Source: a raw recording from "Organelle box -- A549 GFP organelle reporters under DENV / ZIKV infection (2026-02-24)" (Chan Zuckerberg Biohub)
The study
Live A549 human lung adenocarcinoma cells, each well carrying one GFP-tagged organelle marker, were imaged in 3D every 6 hours on a spinning-disk confocal in two uninfected wells, a Dengue-virus well and a Zika-virus well.

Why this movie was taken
It is one of 17 uninfected control fields (wells A2 and B2) for the TOMM70 marker, for comparison with 9 Dengue (C2) and 9 Zika (D2) fields; this one is from well B2. Nobody chose it for what it shows. Left panel: GFP-TOMM70 (mitochondrial outer membrane), a maximum projection that may not span the whole cell depth, shown reduced in size at gamma 0.7; the brightest parts can saturate. Right panel: label-free phase of the same field, one plane. Scale 0.352 µm per pixel. Only 4 frames, at 0, 6, 12 and 18 h after the first frame; filming began a few hours after virus was added to the infected wells. Cells can move, divide or detach unseen between frames. No bleaching, drift or focus correction; contrast is fixed across movies. Fields of one well may overlap and are not independent replicates.

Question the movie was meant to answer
Without virus, what do the cells and their TOMM70-labelled mitochondria look like over 18 h, and does anything change?

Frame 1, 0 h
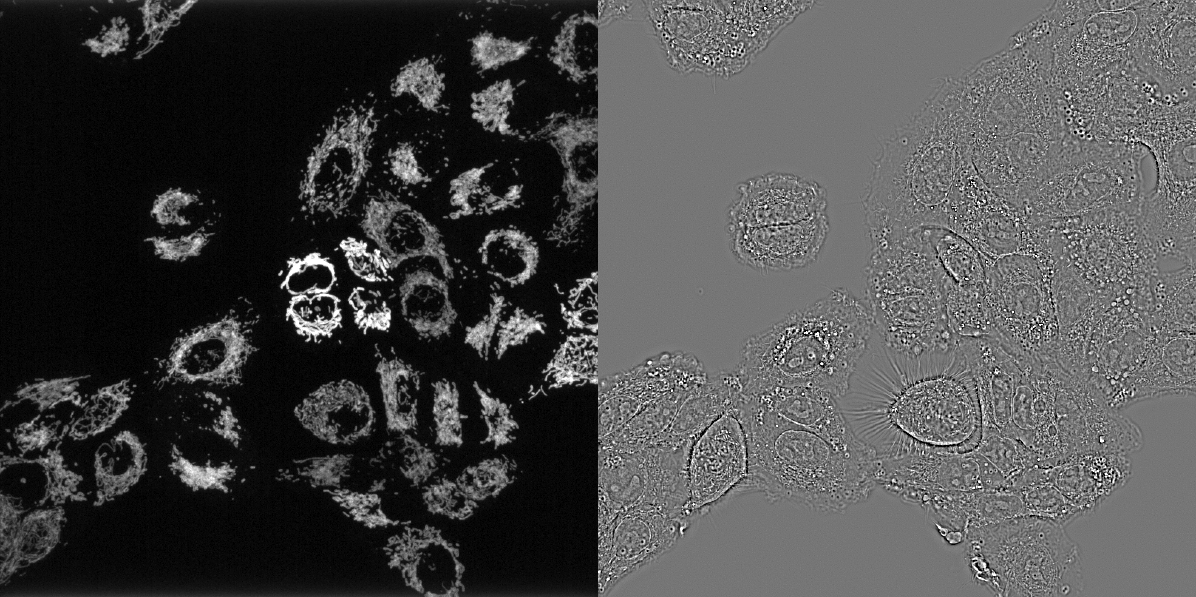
These are A549 lung epithelial cells growing in cohesive islands with open substrate between them, and their mitochondria are outlined by GFP-TOMM70. TOMM70 is an outer-membrane import receptor. It takes chaperone-bound precursors, notably inner-membrane carriers, and passes them to the TOM pore; other work also links it to MAVS antiviral signalling (PMC7583919, PMC12667937). The marker therefore reports where mitochondria lie and how they are shaped, not how well they respire or import. Mitochondria normally fuse, divide and travel along microtubules, and this well shows how far that remodelling goes without virus, as a baseline for Dengue and Zika.

At this point the population looks healthy and attached, covering about two-thirds of the field. Most cells hold short-to-medium tubules packed around or beside a dark nucleus, with sparser pieces toward the periphery, so there is no general collapse or fragmentation. A compact cluster of four cells, and a second, smaller group at the right-hand edge of the sheet, carry far more GFP than their neighbours, probably because related cells share high reporter expression; near-saturation makes their tubules look thicker. An isolated pair meets along a straight border, each partner with its own mitochondrial crescent, and is probably a recent division. In the lower part of the main island, one contracted cell trails radiating retraction fibres but keeps a mitochondria-poor nuclear zone, so it may be retracting, approaching mitosis or respreading after it. A second contracted, sharp-edged cell sits within the left-hand group, so such rounding is not unique to one place.

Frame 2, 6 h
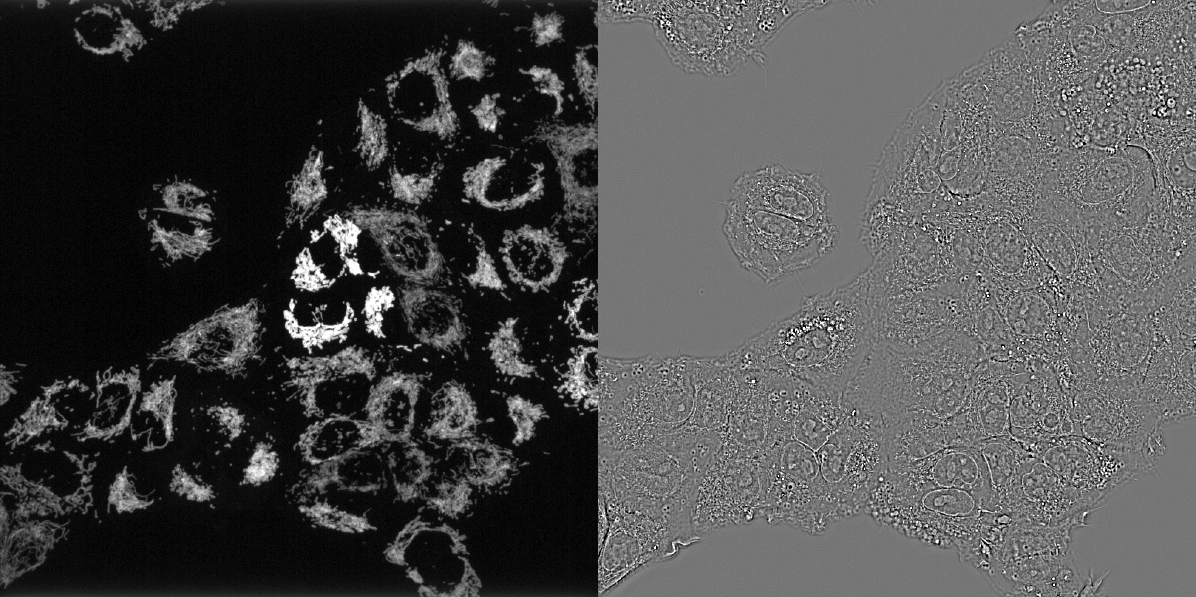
The islands are becoming a more continuous sheet: cells at the facing margins have spread and closed the gap between the left-hand group and the main island, so thin, flat cytoplasm now lies where retraction fibres crossed open substrate. Lamellipodial spreading followed by new cell contacts is the probable route.

The contracted cell is gone as such, and flat, closely packed cells fill its area. Where it lay beside one elongated neighbour, two broad cells with mitochondria around dark nuclei now lie against that neighbour, one more cell than before. The contracted cell in the left-hand group has likewise given way to flat cells. The simplest reading is that at least one of these cells divided unseen and the products respread, although cells sliding in from nearby remain possible; lasting retraction or death is less likely.

The isolated pair stays joined and has flattened, with a nucleus clearly visible on each side of the border, which has tilted slightly, and mitochondria now reaching that border. This fits daughters respreading after division.

Mitochondria have been repositioned more than reshaped. In the high-expressing cluster, rings have given way to lopsided crescents and clumps, probably as nuclei and microtubules reorient in crowded cells, though saturation hides fine structure. Elsewhere tubules persist around nuclei, without general fragmentation, so substantial rearrangement occurs without virus.

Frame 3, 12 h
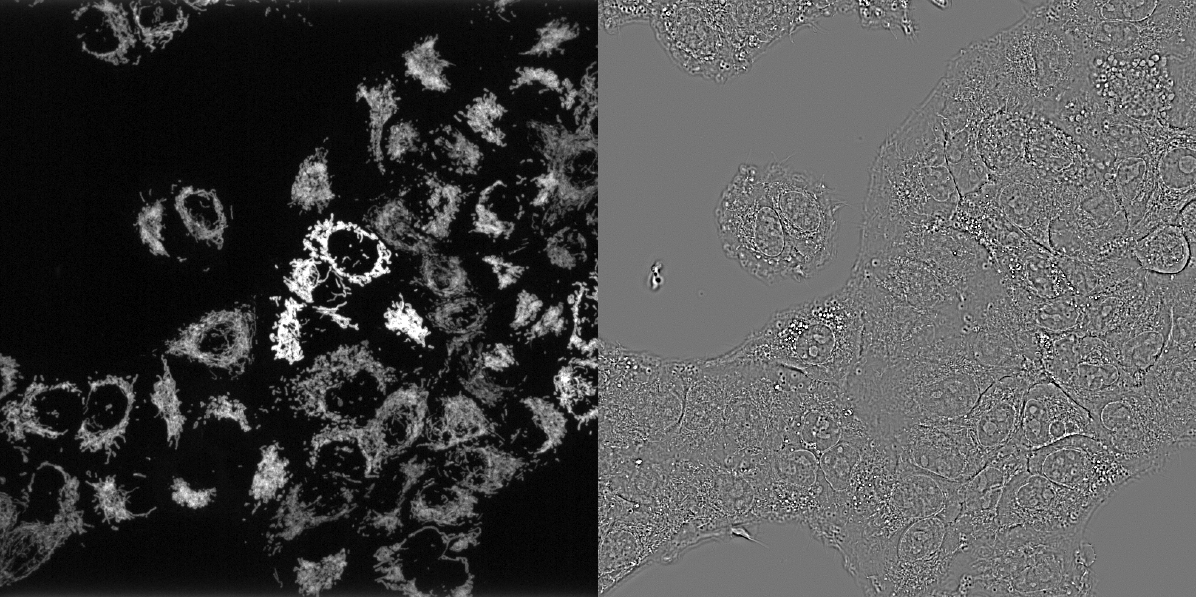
The uninfected sheet keeps expanding and rearranging. Cells along the main island's lower margin have advanced over open substrate, and the island above has extended along its own edge, so cells now cover nearly three-quarters of the field. Lamellipodial crawling probably drives this, perhaps with proliferation and cells arriving from outside the view. The isolated pair stays joined, but its shared border has turned through roughly 45 degrees, with a mitochondrial ring in one partner and a crescent at the outer side of the other. Two adherent cells may rotate together when their crawling is polarised, and freely growing epithelial clusters do rotate spontaneously in other work (PMC9943890), though individual repositioning could also explain it.

In the high-expressing cluster, one cell now has a broad perinuclear ring and long, thin tubules run between the dense masses, so the earlier lopsided crescents look like reversible repositioning rather than collapse. A large cell below it has shorter, scattered mitochondria, but other cells keep tubules, so any fragmentation is local.

Toward the right side of the sheet, one compact cell is outlined by a sharp, rounded border, with dim mitochondria packed inside. It may be approaching or leaving mitosis, or may simply be squeezed by neighbours.

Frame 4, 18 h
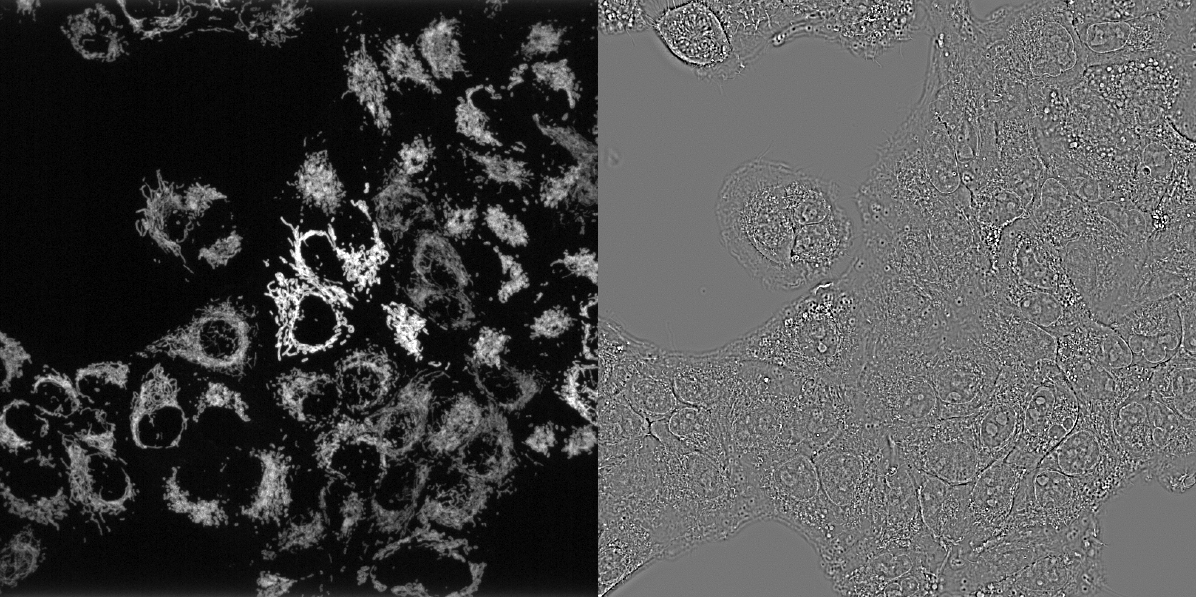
The isolated doublet has become a group of three cells, so one partner probably divided during the last six hours. The partner that held a mitochondrial ring is replaced by two smaller cells separated by a new border, their mitochondria in crescents on opposite outer sides, as expected of daughters soon after cytokinesis; the new border meets the older one at a T-junction. Division itself was not seen, and arrival of a cell from the sheet is possible but less likely in this compact group. The undivided partner has fanned its mitochondria into long tubules toward its outer edge, consistent with transport along microtubules. The trio has a broad, smooth lamella, and the strip separating it from the sheet has narrowed from about 9 to 4 µm, so it may soon join.

The sheet still closes open substrate: its upper margin and the island above have both advanced until their thin edges meet or nearly meet, and cells cover about 78% of the field. Crawling and proliferation probably both contribute.

In the high-expressing cluster, a lower cell now has the perinuclear ring, while the cells above carry crescents and long, branched tubules. More elongation could mean fusion outpacing fission, though flatter cells would also show tubules better.

The sharply rounded cell at the right has no clear successor, so its fate stays open. Another compact, sharp-edged cell in the upper island may be entering or leaving mitosis. Across 18 h the uninfected baseline is therefore spreading, probable division and mitochondrial remodelling, with no general fragmentation or obvious cell loss.

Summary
Uninfected A549 cells crawl, spread and probably divide as cohesive epithelial islands while repositioning their mitochondria, which GFP-TOMM70 outlines through the outer membrane. At 0 h, islands were separated by open substrate, and mitochondria formed perinuclear rings, crescents and tubules. By 6 h, cells had closed the gap between the left-hand group and the main island, and flat cells, one more than before, occupied the place of the contracted cell with retraction fibres. By 12 h the lower margin and the island above had advanced, and by 18 h the sheet's upper margin met or nearly met that island. Cell cover rose from about 65% to 78% of the field, and total TOMM70 signal rose in proportion, so the sheet did not simply thin out; growth, division and cells entering the view could all add to it. The isolated doublet's border turned between 0 and 12 h, and by 18 h three cells stood in its place, so one partner probably divided. No mitotic figure was caught with certainty. In the high-expressing cluster, rings gave way to crescents and clumps at 6 h, then rings and long tubules at 12–18 h. Microtubule-based transport, fusion and fission, and changing cell shape could all contribute. TOMM70 signal does not measure respiration, import or antiviral signalling.

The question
Without virus, cells remain attached and spread into a more continuous sheet, with probable divisions, while mitochondria keep changing position and, locally, shape. All four frames show tubular networks around nuclei, with no general fragmentation, collapse or obvious cell loss. Comparing 0 with 6 h shows gap closure best, 12 with 18 h the doublet becoming three cells; 12 and 18 h show longer tubules in some cells. Two other uninfected fields, one from this well and one from the second uninfected well, also fill in, so spreading is not peculiar to this field. The movie answers the descriptive question clearly for this field, but only partly for the baseline: one field cannot give well-to-well variation, and six-hour gaps hide divisions, deaths and organelle dynamics. Perinuclear clustering, crescents or local short mitochondria in infected wells would not, by themselves, indicate infection.

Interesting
First, the isolated doublet's border turned progressively from 0 to 12 h before a third cell appeared at 18 h. This could be coordinated rotation of polarised partners followed by division of one; I am sure of the border's reorientation and of three cells at the end, but not of rotation, its direction or number of turns, nor that the third cell is a daughter. Imaging every few minutes with a nuclear marker, with and without Rac inhibition, would test it.

Second, a compact group of four cells, and a smaller one at the right-hand edge, keep much higher GFP-TOMM70 throughout. This could be clonally inherited expression; persistence is clear, common ancestry only plausible. Lineage tracking and sorting high and low cells would test heritability, and comparing their networks with an independent mitochondrial marker would show whether expression alters shape.

Third, a few cells, notably in the upper right of the sheet and at the left-hand bridge, hold abundant round, refractile inclusions in phase across the frames. They could be lipid droplets, vacuoles or lamellar bodies, which A549 cells can make. Their presence is fairly certain, their identity unknown. Neutral-lipid, LysoTracker and ABCA3 labelling would distinguish them.

